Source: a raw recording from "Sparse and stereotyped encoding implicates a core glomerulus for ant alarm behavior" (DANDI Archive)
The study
The authors image odour-evoked calcium responses in the antennal lobe, the brain's first smell centre, of living clonal raider ants (Ooceraea biroi). They ask how alarm pheromones are represented across glomeruli, and how alike this is between individuals. Alarm pheromones, general odorants and a paraffin oil control were tested.

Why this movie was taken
It is one of many recordings, from the one-sided alarm pheromone series, and was not chosen for what it shows. A worker 91-98 days into adulthood expresses GCaMP6s in olfactory sensory neurons (ObirOrco-QF2, 15xQUAS-GCaMP6s; also ie1-DsRed); a glomerulus brightens as calcium rises in their axons. Right antennal lobe; up is lateral, right anterior, though the picture may be rotated or mirrored. 4-methyl-3-heptanone (12%) was given from 2.3 to 7.3 s. Two-photon, 40 volumes, about 1.2 s apart, 0-47.18 s; 0.385 µm per pixel. Left: fluorescence, maximum projection of 8 of 33 planes (35-140 µm deep, 15 µm apart), dim planes brightened. Right: largest rise among the planes over the first two volumes, black 0% or less to white +156%; falls are not shown. Sideways movement was cancelled in each plane, but remaining movement or depth drift can cause speckle, patches or bright edges. Depth is lost in projection.

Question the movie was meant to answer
Does fluorescence in the antennal lobe change around the odour pulse and, if so, where, when and for how long?

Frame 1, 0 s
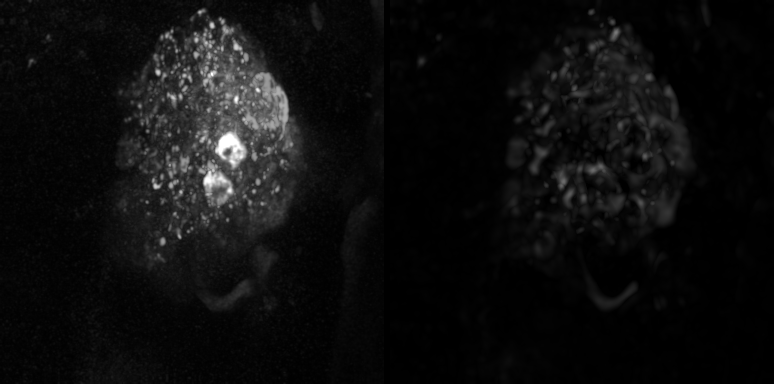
The antennal lobe is at rest, before the odour arrives. Olfactory sensory neurons in the antenna send their axons here. From work in insects, neurons sharing a receptor type generally converge on one glomerulus, where they synapse onto projection neurons and local interneurons; the clonal raider ant has roughly 500 glomeruli. When an odorant opens receptor–Orco channels, the neurons fire and calcium enters their terminals, so GCaMP6s brightens in the glomeruli they supply. It reports sensory input, not the lobe's output. In 2.3 s the ant receives 4-methyl-3-heptanone, an alarm pheromone that in this species drives nestmates to panic and leave the nest, and the question is whether few or many glomeruli respond.

Resting fluorescence already outlines the lobe, with two very bright compact bodies near its centre and a smoother rounded region at the anterior edge. These probably differ in reporter expression, axon density or resting calcium, and brightness alone cannot separate these. The many small puncta could be axonal swellings or autofluorescent granules. The curved band beyond the lobe may be an axon bundle.

The faint scattered rises do not fill any discrete glomerulus strongly. This volume helps define its own baseline, so they most likely reflect noise and slight tissue movement, setting the floor a real response must exceed.

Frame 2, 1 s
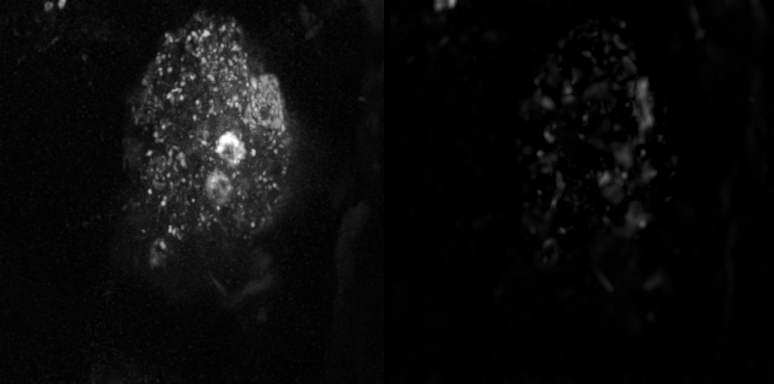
The antennal lobe is still waiting for odour, which arrives in 1.3 s, so none of this change can be a response to the pheromone. The brain has probably shifted in depth, perhaps through haemolymph pumping or muscle contraction. Many puncta are rearranged at once, the two central bodies now look more ring-like, and a small body appears at the lobe's posterior-medial edge. Sensory axons would not remodel within about a second, so different slices through the same neuropil explain this better than calcium.

The strongest rise within the lobe is a strip along its anterior edge, as expected if a boundary moved, though spontaneous firing in some axons cannot be excluded. Because the baseline comes from only these two volumes, tissue brighter in one must appear to fall in the other. The earlier note's "slight" movement was an understatement, and the anterior region's smoothness, now grainy, was not a fixed property. A real odour response should fill whole glomeruli and outlast such jumps.

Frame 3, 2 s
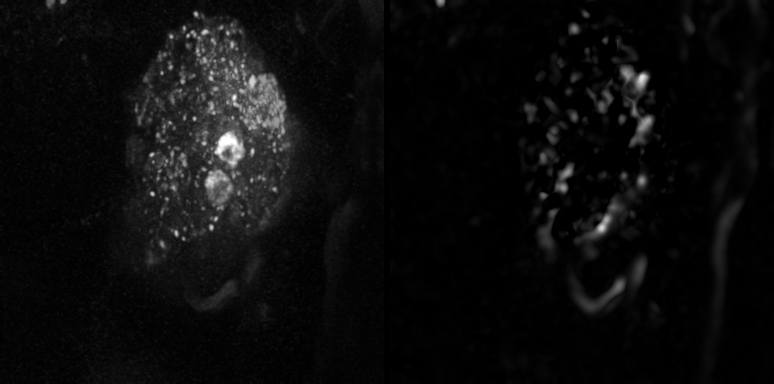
The alarm pheromone pulse has only just begun, as this volume starts about 0.1 s after the nominal onset, so sensory neurons have had little time to drive a calcium rise in their terminals. Most of the change still looks like the brain moving in depth. The strongest rises trace the lobe's anterior and anterior-medial rim, and the curved band medial to the lobe and a long strip well anterior of it brighten too. Odour-driven axons should not light up tissue borders on this scale, while a shift in the tissue would. The lobe's fine texture resembles the first volume no better than it did at 1 s, so the brain has not returned. The two central bodies remain dimmer than at the start and register no rise, and the posterior-medial body has shrunk to faint puncta, as different slices through the same neuropil would give.

Two compact patches at the anterior edge could hold an early sensory response, but they adjoin the rim that already rose before odour. Persistence through the pulse, filling a whole glomerulus, would separate calcium from movement.

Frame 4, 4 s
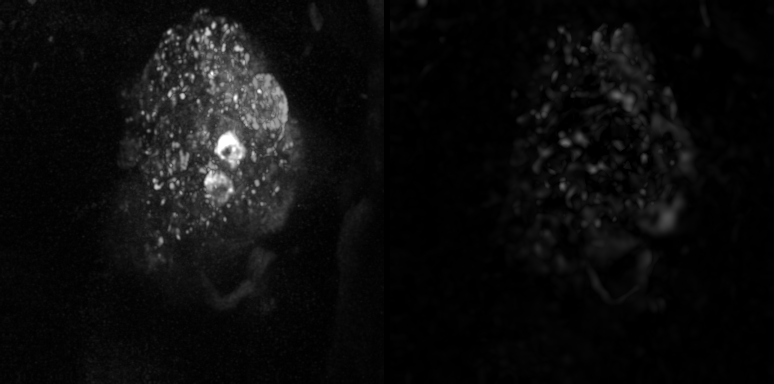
The antennal lobe shows no strong calcium response about 1.3 s into the alarm pheromone pulse, though sensory axons may be starting to respond weakly in places. The two anterior patches left open as candidates have faded from their former positions while odour is still on, and so has the bright anterior-medial rim, so movement explains them better than sustained firing. The anterior region is smooth and sharply bounded again and the upper central body more ring-like, suggesting another depth shift.

What remains is weaker and more diffuse. The best new candidate is a soft patch at the anterior-medial edge, where dim, smooth neuropil is now visible; a small pair of spots beside the anterior region is another. Either could be axon terminals in a glomerulus beginning to load with calcium, but the curved band still rises faintly too, so tissue entering the slice is as likely. Any broad, strong activation would have to come later, if the odour reaches the antenna late or calcium builds slowly.

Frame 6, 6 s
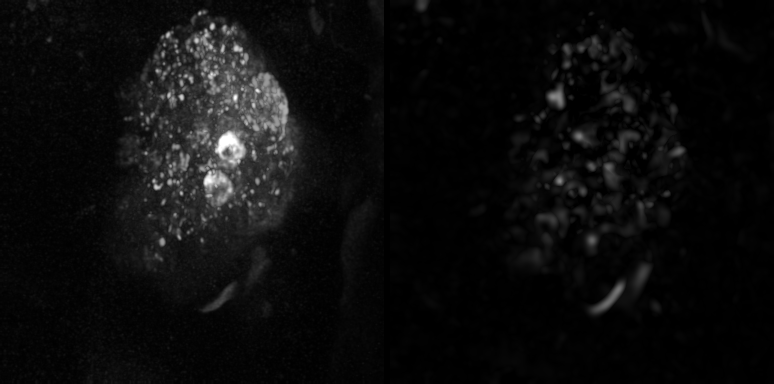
The antennal lobe still shows no broad calcium rise about 3.7 s into the pulse, so the alarm pheromone is not strongly driving most sensory axons, at least in the planes shown. The anterior-medial patch I called the best candidate vanished within one volume while odour was on, so it was probably tissue passing through the slice.

Three small spots now fit a response better: one near the posterior-lateral edge, one just posterior-lateral to the upper central body, and one in the medial lobe. The posterior-lateral one is the clearest. It climbs from about 20% to 60% between 4 and 5 s and to about 70% here, although the lobe's texture at 5 s closely matches the first volume. Calcium loading into the terminals of one glomerulus probably explains this step better than a shift. The other two also hold for two volumes.

Movement remains a serious rival for those weaker spots. The curved band has broken into separate segments, one rising as strongly as these spots, and the anterior region is grainier again. The many weak crescents look like shifted glomerular borders, although sensory terminals concentrated at glomerular rims, as in some insects, could contribute. Decay after odour ends would favour calcium.

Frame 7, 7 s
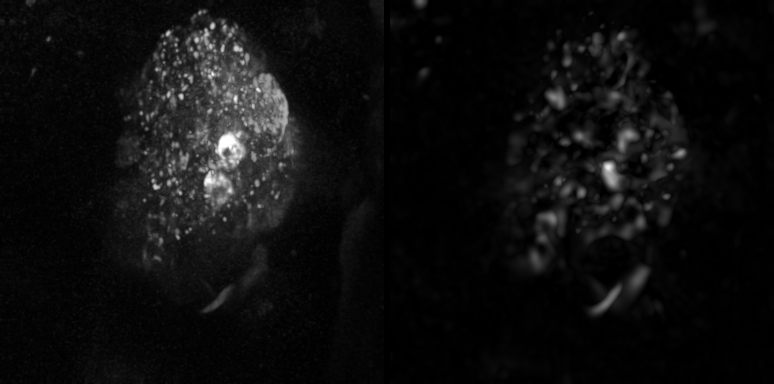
The antennal lobe reaches the end of the pulse, as this volume starts almost exactly at odour offset, still without a broad calcium rise. The strongest rises now lie along the lateral side of each of the two central bodies, both faint a volume ago and clearly stronger here; the lower body's nearly triples, to about 100%. Sensory axons in two glomeruli are probably loading with calcium late in the odour. The delay need not be unusual: in related recordings, responses were typically not detected in the first five volumes (PMC11265976). But neither body fills, and matching crescents on the same side of two very bright structures are also what a small displacement would give.

Of my three earlier candidates, the medial spot has faded, so it was probably not a sustained response. The posterior-lateral one holds and the one beside the upper central body persists but weaker. Crescents near the posterior-medial margin have strengthened too, yet the curved band still rises alongside them and the anterior region is smoother again, so the brain is probably still shifting. The volumes after offset will show whether the central pair decays, as odour-driven calcium should.

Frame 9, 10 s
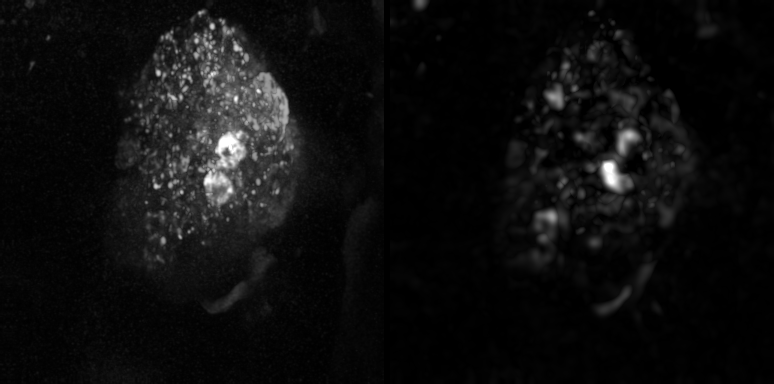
The sensory axons supplying the two central bodies are probably carrying a late, local calcium rise: both signals keep climbing after odour offset, to about 2.4 s past it. The lower body's rise, now the strongest in the lobe, brightens and spreads volume by volume into a thick hook, reaching about 150%; the upper gains less, to about 90%. Meanwhile the curved band and many surrounding speckles and arcs weaken, so these two changes do not follow the tissue movement. The lobe's texture now matches the first volume about as closely as at 5 s, when the lower body rose by only about 30%. In a repeat recording from this ant with the same odour, rises on the same two bodies also grow from about 7 s, with a similar hook on the upper one. All this favours calcium.

Odour lingering at the antenna, prolonged firing and GCaMP6s's slow decay could all carry the signal past offset, so my earlier demand for prompt decay was too strict. Each rise still occupies only part of its body, towards the lateral side, so a small drift confined to those planes cannot be excluded.

The posterior-lateral spot persists, and part of the posterior-medial patch holds while its lower portion fades. There is still no lobe-wide activation.

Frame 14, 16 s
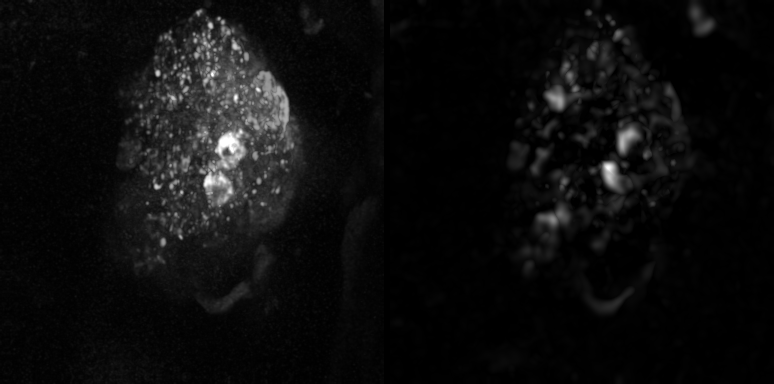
The two central bodies stay elevated long after the pheromone pulse. The lower one reaches the top of the displayed range, about 156%, so its true peak is hidden, and it fluctuates: it dips about 5 s after offset, recovers for two volumes, then drops again by about 8.4 s after offset. The last drop resembles the transient dip, so it cannot yet be called decay. The upper body's rise stays roughly steady near 90%.

This plateau outlasts what GCaMP6s's decay alone should produce, so the sensory axons are probably still firing, perhaps because odour lingers. Another ant given a different alarm odorant, 4-methyl-3-hexanol, shows a compact lobe response that starts at a similar time and stays high even longer, so length alone does not argue against calcium. Slow depth drift remains possible because both rises keep to one side, but the lobe's texture has changed little since odour offset. A body outside the lobe begins to rise only in the last volume, well after the central pair did. The curved band flips repeatedly between two shapes, and the lower posterior-medial and anterior-medial patches come and go, so the brain is still rocking, probably from pumping or muscle; this could cause the dips.

The posterior-lateral spot and upper posterior-medial patch persist. There is still no lobe-wide response.

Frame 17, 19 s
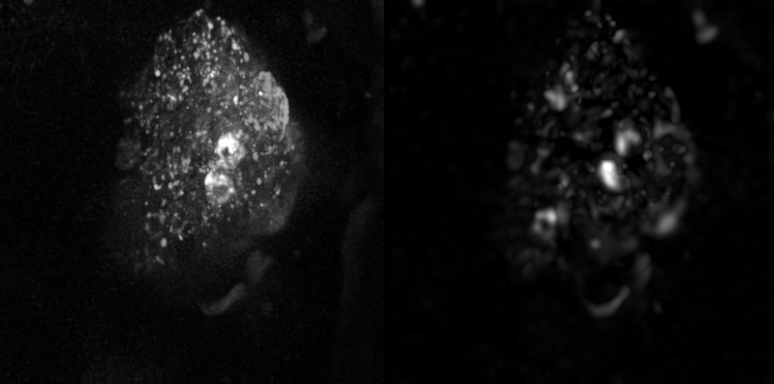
The lower central body's signal recovers within one volume and stays near 145% to about 12 s after offset, so its last drop was not the start of decay. The upper body remains elevated. If this is calcium, sensory axons must still be active, perhaps through lingering odour. The lower rise still keeps to one side of its body, as a lasting shift in depth could also do, but the lobe's texture in the first of these volumes matches the start of the recording about as well as at 5 s, when this rise was about a fifth as large. Lasting calcium is therefore the likelier main cause.

The strongest new rise is at the anterior-medial edge, where a patch appears with an arc along the lobe's margin, weakens, then returns stronger. The earlier candidate here came and went too, and dim, smooth neuropil is visible there now, so tissue moving through the slice probably explains it better than delayed firing. The posterior-medial patch ends as a small ring, probably a glomerular border entering the slice, although rim terminals holding calcium are possible. The curved band again switches shape and back, so rocking continues. The posterior-lateral spot persists, and no lobe-wide response appears.

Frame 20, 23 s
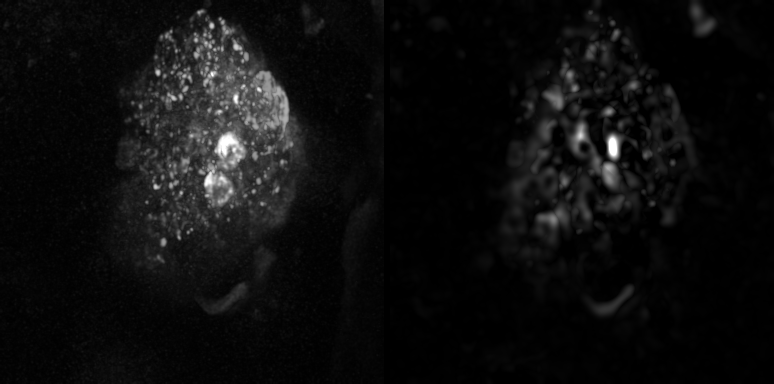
The antennal lobe gives no clear sign of renewed sensory input about 16 s after the pheromone pulse; the brain has probably shifted again, at least in some planes. The lower central body's signal dips, recovers for one volume, then falls below its dip level, to about half its plateau, and the anterior-medial patch fades and returns in step with it. Separate glomeruli could fluctuate together, but the curved band changes shape over the same volumes, so shared movement is likelier. Movement therefore adds to the lower body's fluctuations, without necessarily explaining the slower rise beneath them.

In the last volume the upper body's hook-shaped rise becomes a compact, very strong patch toward its posterior side. A burst of firing in its axons is possible, but a new patch beside a dark hole and a web of faint arcs appear posterior to it at once, as displaced glomerular borders would. The posterior-lateral spot and posterior-medial ring persist but are weaker. If the upper patch is calcium, it should outlast these arcs.

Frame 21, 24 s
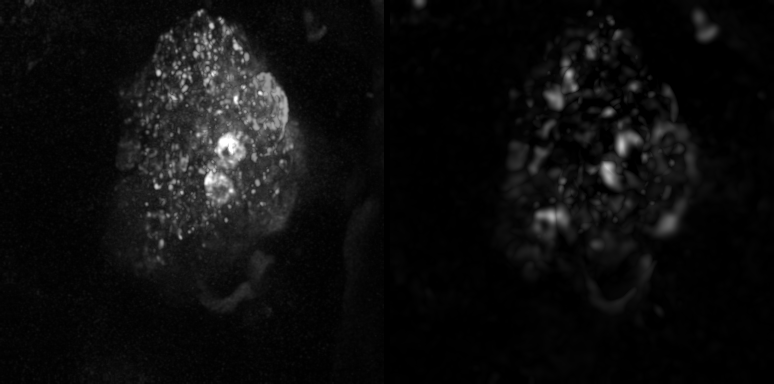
The brain has probably rocked back towards its earlier position, at least in the planes holding the upper central body, about 17 s after the pheromone pulse, which argues against a burst of sensory firing there. That body's very strong patch failed the test I set: within one volume it gives way to the earlier, weaker hook, and the patch beside the dark hole and much of the surrounding web of arcs vanish with it. GCaMP6s could dim noticeably in 1.2 s, but calcium decay would not restore an old shape while displaced borders disappear.

The lower body's rise, the anterior-medial patch and the posterior-medial ring strengthen together as the curved band changes shape again, so these sites still share much of their fluctuation with movement. The central pair, ring and posterior-lateral spot return in familiar forms. A brain position poorly matched by the two-volume baseline could give part of this. But the lobe's texture matches the first volume about as well as at 5 s, when the lower body rose by only about 30%, against about 90% here, so lasting calcium in its axons probably contributes.

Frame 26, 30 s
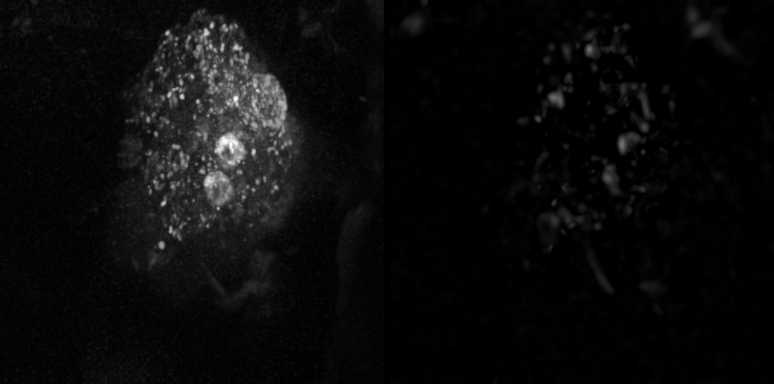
The antennal lobe loses most of its apparent rises by about 22 to 23 s after the pheromone pulse, probably because the brain has shifted rather than because sensory axons all fell quiet. In the last volume the central pair, posterior-medial ring and posterior-lateral spot all weaken, and the anterior-medial patch disappears. A body outside the lobe, beyond its anterior-lateral edge, gains a long tail at the same moment. Calcium decay in sensory terminals would not reshape that, though overall dimming, of about 8%, could add to the fall.

Before this the sites did not move together. The lower central body peaks about 1 s before the anterior-medial patch, then halves to about 45% a volume before the shift, while the upper holds and the lobe's texture still matches the first volume. Falling calcium in the lower body's axons is a good candidate for that step. The anterior-medial patch is absent at one appearance of the split form of the curved band and strongest at the next, so my claim that these sites fluctuate in step was too simple. Planes scanned in turn would also catch each jolt differently. One low volume cannot show that a response has ended.

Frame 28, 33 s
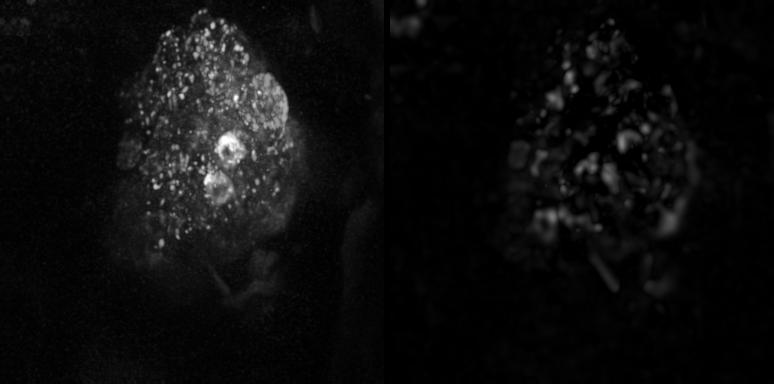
The antennal lobe's apparent rises partly return within one volume, about 24 s after the pheromone pulse, so the low volume was not the end of a response. The lower central body regains only about 60%, well short of its level a few volumes before the drop, as the posterior-medial ring and anterior-medial patch recover too. Sensory axons could fire again this fast, but the body outside the lobe changes shape and almost loses its rise at the same time, leaving a faint tail. The lobe's texture stays closer to the low volume than to those before it, so the brain has probably moved again without returning to its earlier position.

A volume later the sites part again: the lower body's rise weakens while the upper's stays nearly steady, and a patch just posterior to the lower body strengthens. The patch could be axon terminals in another glomerulus, but faint arcs spread across much of the lobe at the same time, a rounded body appears at its posterior edge, and the curved band splits into segments. Displaced glomerular borders explain this better than a delayed, widespread pheromone response. The posterior-lateral spot persists through all three volumes, so it remains a candidate for weak, lasting calcium, though a fixed depth offset could also hold it.

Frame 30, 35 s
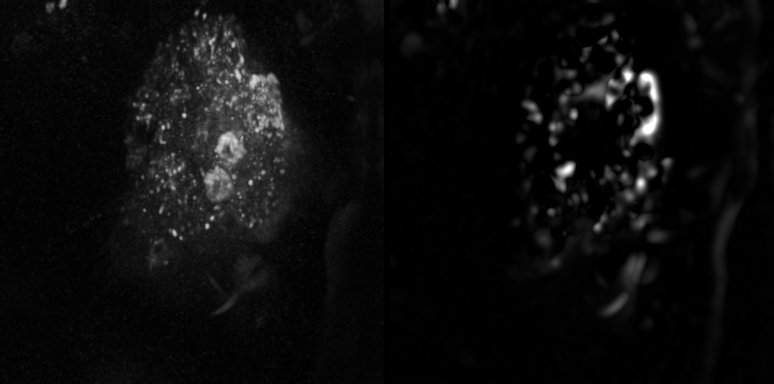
The whole brain has probably lurched about 28 s after the pheromone pulse, overwhelming any sensory signal. For one volume the antennal lobe keeps its earlier pattern, with the anterior-medial patch strengthening and an arc spreading along the margin. Then that pattern collapses: the central pair's rises, the anterior-medial patch and the posterior-medial ring vanish, while a very strong crescent appears at the anterior edge.

A burst of firing in the anterior glomeruli's axons could brighten them, but that region also turns from rounded and smooth to squarer and grainy, and its rise hugs the outer border. Puncta near the lateral tip look streaked, the curved band changes shape, and a long strip far anterior of the lobe rises too, as it did with the anterior rim at 2 s, before odour could plausibly have acted. Axonal calcium would not do all this within 1.2 s.

The posterior-lateral spot, my most durable candidate, is missing from its former position. The lobe as a whole dims by about a fifth, so different tissue now fills the slices and the loss says little about calcium at that site.

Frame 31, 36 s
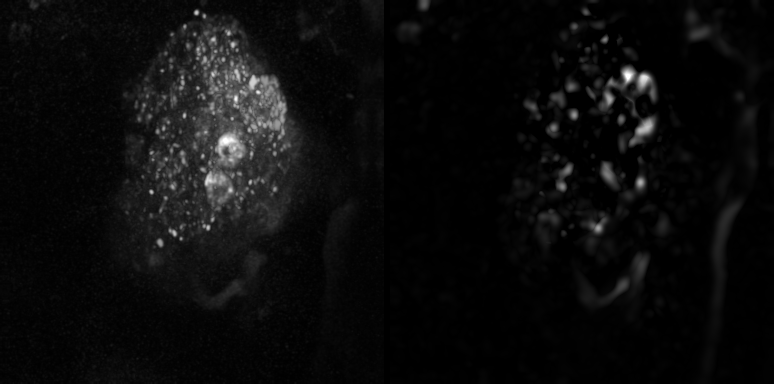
The brain is probably settling part of the way back after its lurch, about 29 s after the pheromone pulse, so the strong anterior signal was not a sustained burst of sensory firing. Within one volume the crescent loses its middle and dims into two separate patches, while the anterior region regains its rounded outline and the curved band rejoins into a continuous hook. Decaying axonal calcium could dim the crescent, but would not restore those shapes.

The return is incomplete. An elongated rise reappears on the lower central body, yet the upper one, now a clear ring with a dark core, shows almost none. Sensory axons in the lower body's glomerulus might hold some calcium, but its rise vanished with the lurch and returns as the tissue recovers, so it still depends on brain position. Partial recovery at an intermediate depth explains this mixture best, and no lobe-wide response appears.

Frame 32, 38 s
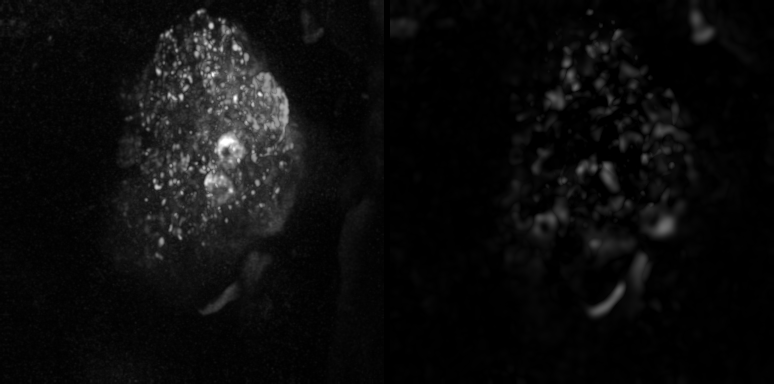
The brain has probably moved most of the way back to its position before the lurch, about 30 s after the pheromone pulse. The two strong anterior patches disappear within one volume as the anterior region turns smooth and sharply bounded and the long strip far anterior of the lobe stops rising. Quieting sensory axons could dim the patches, but would not change those structures.

The earlier pattern returns at the same moment: the anterior-medial patch reappears where dim, smooth neuropil is visible again, the posterior-medial ring is back, and the curved band splits into segments. A patch near the posterior-lateral edge may be my old candidate, returning with brain position.

The lower central body's rise barely changes, so it is less sensitive to this step than the anterior sites. Weak, lasting calcium in its axons remains possible, but the lurch abolished it, and the upper body still shows little rise, so recovery is incomplete.

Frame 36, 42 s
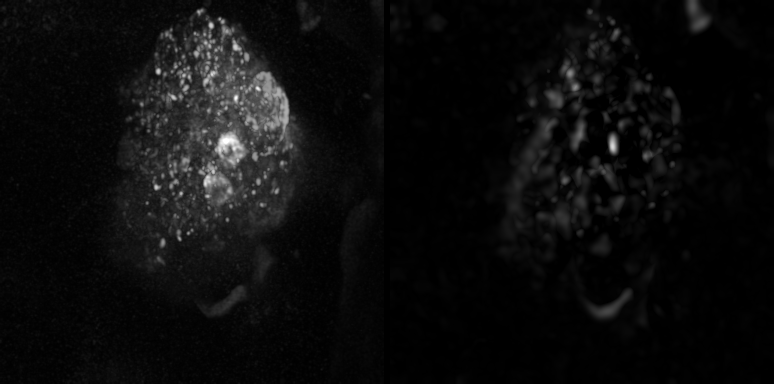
The brain is probably still rocking between a few positions, about 35 s after the pheromone pulse, rather than receiving a new burst of sensory input. A compact rise appears on the posterior side of the upper central body, holds for two volumes, vanishes for one, then returns as the strongest in the lobe. Its sensory axons could fire intermittently, but when it vanishes the curved band also loses its hook and a diffuse strip along the posterior margin fades, and all three come back together. It also returns with a patch beside a dark hole, as at 23 s, so the brain has probably revisited that position.

In the last volume the anterior-medial patch disappears, the posterior-medial ring fades, and the upper body's dark core looks more filled, consistent with another depth shift. The lower body's rise had already weakened a volume earlier, from about 50% to 30%, and it does not recover when the upper body's patch returns. This could include calcium decay in its axons, but two low volumes cannot establish that. No lobe-wide response appears.

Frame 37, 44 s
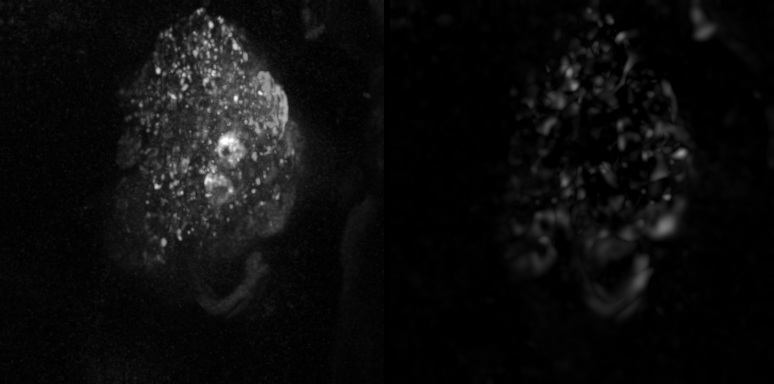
The brain has probably rocked back again, about 36 s after the pheromone pulse, so the strong rise on the posterior side of the upper central body was not sustained sensory firing. Within one volume that rise shrinks to a faint remnant as the body's dark core reopens. The diffuse strip along the posterior margin fades too, and the curved band changes from a compact crescent to a longer, streaked arc. The anterior-medial patch and posterior-medial ring return at the same moment, beside dim, smooth neuropil that is visible again. Falling calcium in one glomerulus and rising calcium in others could mimic part of this, but would not reshape the band.

The lower central body's rise stays weak even though its usual companions have returned. Weak calcium in its axons may therefore have declined, but the upper body is also low, so an incompletely restored position remains as likely. No lobe-wide response appears.

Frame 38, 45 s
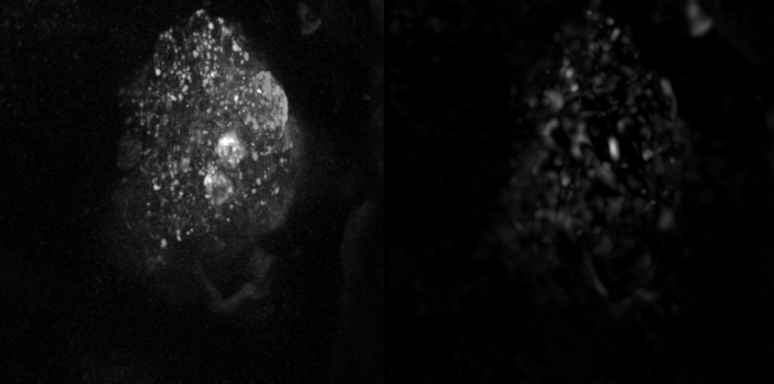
The brain has probably rocked again, about 37 s after the pheromone pulse, towards a position like those seen at 23 and 42 s. Within one volume a compact rise reappears on the upper central body, exactly where its dark core has filled in, beside a patch next to a dark hole and several arcs posterior to it. The anterior-medial patch shrinks to a remnant and the posterior-medial ring disappears. The curved band turns from a broad arc into a thin, angular one, so this is not an identical return.

Sensory axons in the upper body's glomerulus could have fired again, but calcium would not be expected to reshape the band or remove the ring. The rise has now come and gone repeatedly with brain position, long after odour.

The lower body keeps a weak, elongated rise that barely changes, so the decline I raised at 44 s has not progressed. No lobe-wide response appears.

